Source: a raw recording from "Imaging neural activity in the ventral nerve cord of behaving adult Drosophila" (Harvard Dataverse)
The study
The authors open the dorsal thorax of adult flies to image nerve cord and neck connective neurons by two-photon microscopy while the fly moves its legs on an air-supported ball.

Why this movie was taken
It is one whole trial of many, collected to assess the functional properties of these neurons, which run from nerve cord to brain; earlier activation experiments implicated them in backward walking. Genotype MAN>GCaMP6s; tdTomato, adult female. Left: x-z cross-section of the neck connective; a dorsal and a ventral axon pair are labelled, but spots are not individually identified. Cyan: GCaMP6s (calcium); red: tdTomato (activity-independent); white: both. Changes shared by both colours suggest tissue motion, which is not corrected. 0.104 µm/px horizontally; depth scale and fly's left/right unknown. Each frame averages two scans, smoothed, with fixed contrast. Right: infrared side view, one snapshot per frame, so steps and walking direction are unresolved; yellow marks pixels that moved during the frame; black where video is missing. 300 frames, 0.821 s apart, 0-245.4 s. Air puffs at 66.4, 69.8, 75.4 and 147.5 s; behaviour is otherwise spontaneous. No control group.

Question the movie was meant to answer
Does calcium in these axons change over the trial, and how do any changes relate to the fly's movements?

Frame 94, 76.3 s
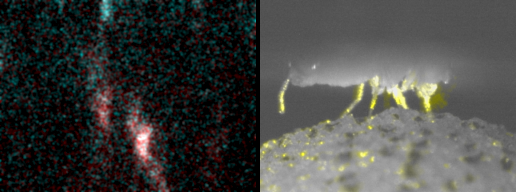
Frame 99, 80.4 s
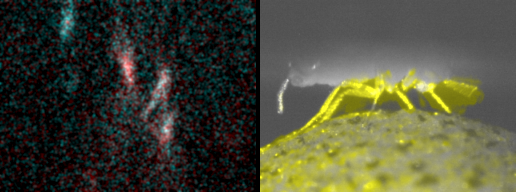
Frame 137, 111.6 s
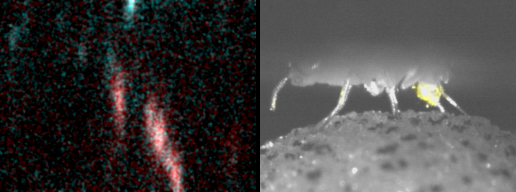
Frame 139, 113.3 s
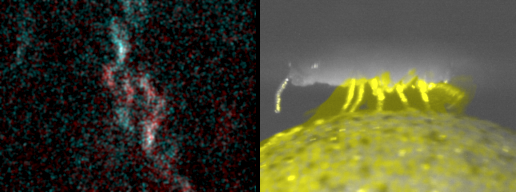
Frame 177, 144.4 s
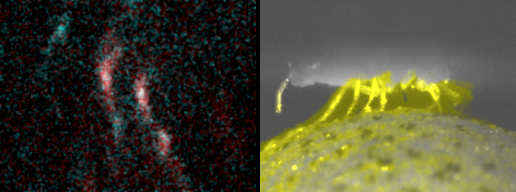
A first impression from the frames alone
Several-second calcium plateau shared by both axons, with tdTomato steady. Seen: GCaMP6s is low at 114.1 s, surges in both axons at 114.9 s, peaks near 118.2 s at almost three times its usual ratio to tdTomato, stays high to about 120 s and then falls by half in little more than a second, before the ball stops at 122.3 s. Known: calcium indicators rise with spiking, and tissue motion should change both fluorophores. Inference: both neurons received sustained shared drive that ended before walking did, so they may encode a distinct state inside the walking bout, such as pushing or backward walking. This is the clearest event of the trial.

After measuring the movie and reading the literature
Known walking-linked nerve signal, sustained for six seconds
Two nerve fibres running from the fly's nerve cord to its brain lit up together for about six seconds in one walking bout; this is real, but long shared rises are common in the other recordings, and paired activity of these cells has already been reported and tied to pushing on the ball.

The test that would name the behaviour cannot be run: one video snapshot per 0.82 s does not resolve pushing or ball direction. My substitutes (ball sharpness, tint strength, foreleg-zone motion) did not separate this event from other walking; rear-appendage movement was weakly higher, with counterexamples.

Moonwalker ascending neurons carry signals from the fly's nerve cord to its brain. In this trial two main labelled axons, presumably the dorsal pair, crossed threshold in only 3 of 27 movement bouts. In one they switched on together and stayed on. The ball began turning at 112.5 s; at 114.1 s both axons were at baseline, at 114.9 s both stood at 2.5 times their median ratio, and they stayed at 2.1-3.2 until 120.7 s. The ball was turning at 121.5 s and still at 122.3 s.

The rise is real. Red stayed at 1.05 and 1.11 times its median, and spots elsewhere did not rise on average. The first reader's timing and amplitude hold, with two corrections. The fall has a half-time of about 1.2 s, close to the 1.14 s the authors use for GCaMP6s, so its speed is the indicator's. Green is clipped at the peak, so the flat top is partly a display effect. Two-scan averaging and the slow indicator could merge brief bursts, but not create a rise in green alone.

Measured per axon in three other movies from two flies, 33 further long events all involve both axons, with axon-axon correlations of 0.95-0.96. One in fly 2 is nearly a twin. Shared activity is thus seen; whether it comes from common input or coupling is untested.

Two inferences need narrowing. That the signal is more than walking holds in flies 1 and 4: fly 4 moved its ball through 25-47 s with a ratio below its resting mean. But in fly 2, 25 of 27 bouts of at least 5 s contained an event, so a walking component remains possible. That activity ends before walking is true of this event but of only 9 of 34 overall.

The source paper already reports bilaterally synchronous dMAN events accompanying pushing with all six legs, and a 2023 study repeats the link to pushing and backward walking, noting that pushing often co-occurs with forward walking. By inference, repeated pushing smoothed by a slow indicator would produce this plateau. What remains unreported, in what I read, is duration and ending. I judge this a good example of a known response, with a small chance of a distinct sustained state.

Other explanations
1. Tissue motion or focus artefact: red 1.05-1.11 times median, other spots flat on average, three ROIs matched. About 2%. 2. General walking signal: against, 3 of 27 bouts here and fly 4 at 25-47 s; for, 25 of 27 bouts of at least 5 s in fly 2 contained an event and drive correlated with walking at 0.5-0.6. About 20% as main driver. 3. Backward walking: test needed is signed ball rotation; cannot be run. The 2023 paper reports it for MANs. About 15%. 4. Rear-appendage movement: 0.22 vs 0.15 of pixels, p=0.005 uncorrected, one of four measures tried; 3 of the 7 strongest movements fell in the event, the other 4 (frames 83, 86, 180, 290) had ratios of about 1 or below. About 8%. 5. Air puff: nearest at 75.4 and 147.5 s; excluded. 6. Display clipping or averaging: each frame averages two scans, is smoothed and clipped; this can flatten the top and merge brief bursts (with the slow indicator) but cannot create a rise in green alone lasting eight frames. The x-z section could let another axon move in, but red is steady and three ROIs rise together.

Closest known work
Nearest: PMC6197219 (opened): same neurons and dataset; synchronous dMAN calcium events linked to pushing. Left as new: only a description of how long rises last and when they end, which is descriptive and not consistent across movies. PMC10076225 (opened, passages): MANs show prominent 'expected' encoding of pushing and backward walking and weaker encoding of forward walking, which often co-occurs with pushing. Same: predicts an active period inside a walking bout. Differs: averages by behaviour, no single-event time course in the passages read. PMC11446846 (not opened, abstract only): halting circuits; no MAN imaging in the abstract.

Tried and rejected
Tissue motion (red steady, controls flat on average). Ball sharpness (p=0.07), tint strength (p=0.13) and foreleg-zone motion (p=0.80): no separation of the event from other walking, so these gave no support for pushing. Rear-appendage motion: nominal difference, counterexamples. Walking start or stop as trigger: weak in this trial. Fast fall as a neural feature: matches the indicator. Ending before walking as a rule: 9 of 34. Uniqueness: 33 long events in three other movies. The earlier whole-field ratio for other movies mixed in a ventral axon; replaced by per-axon ROIs.

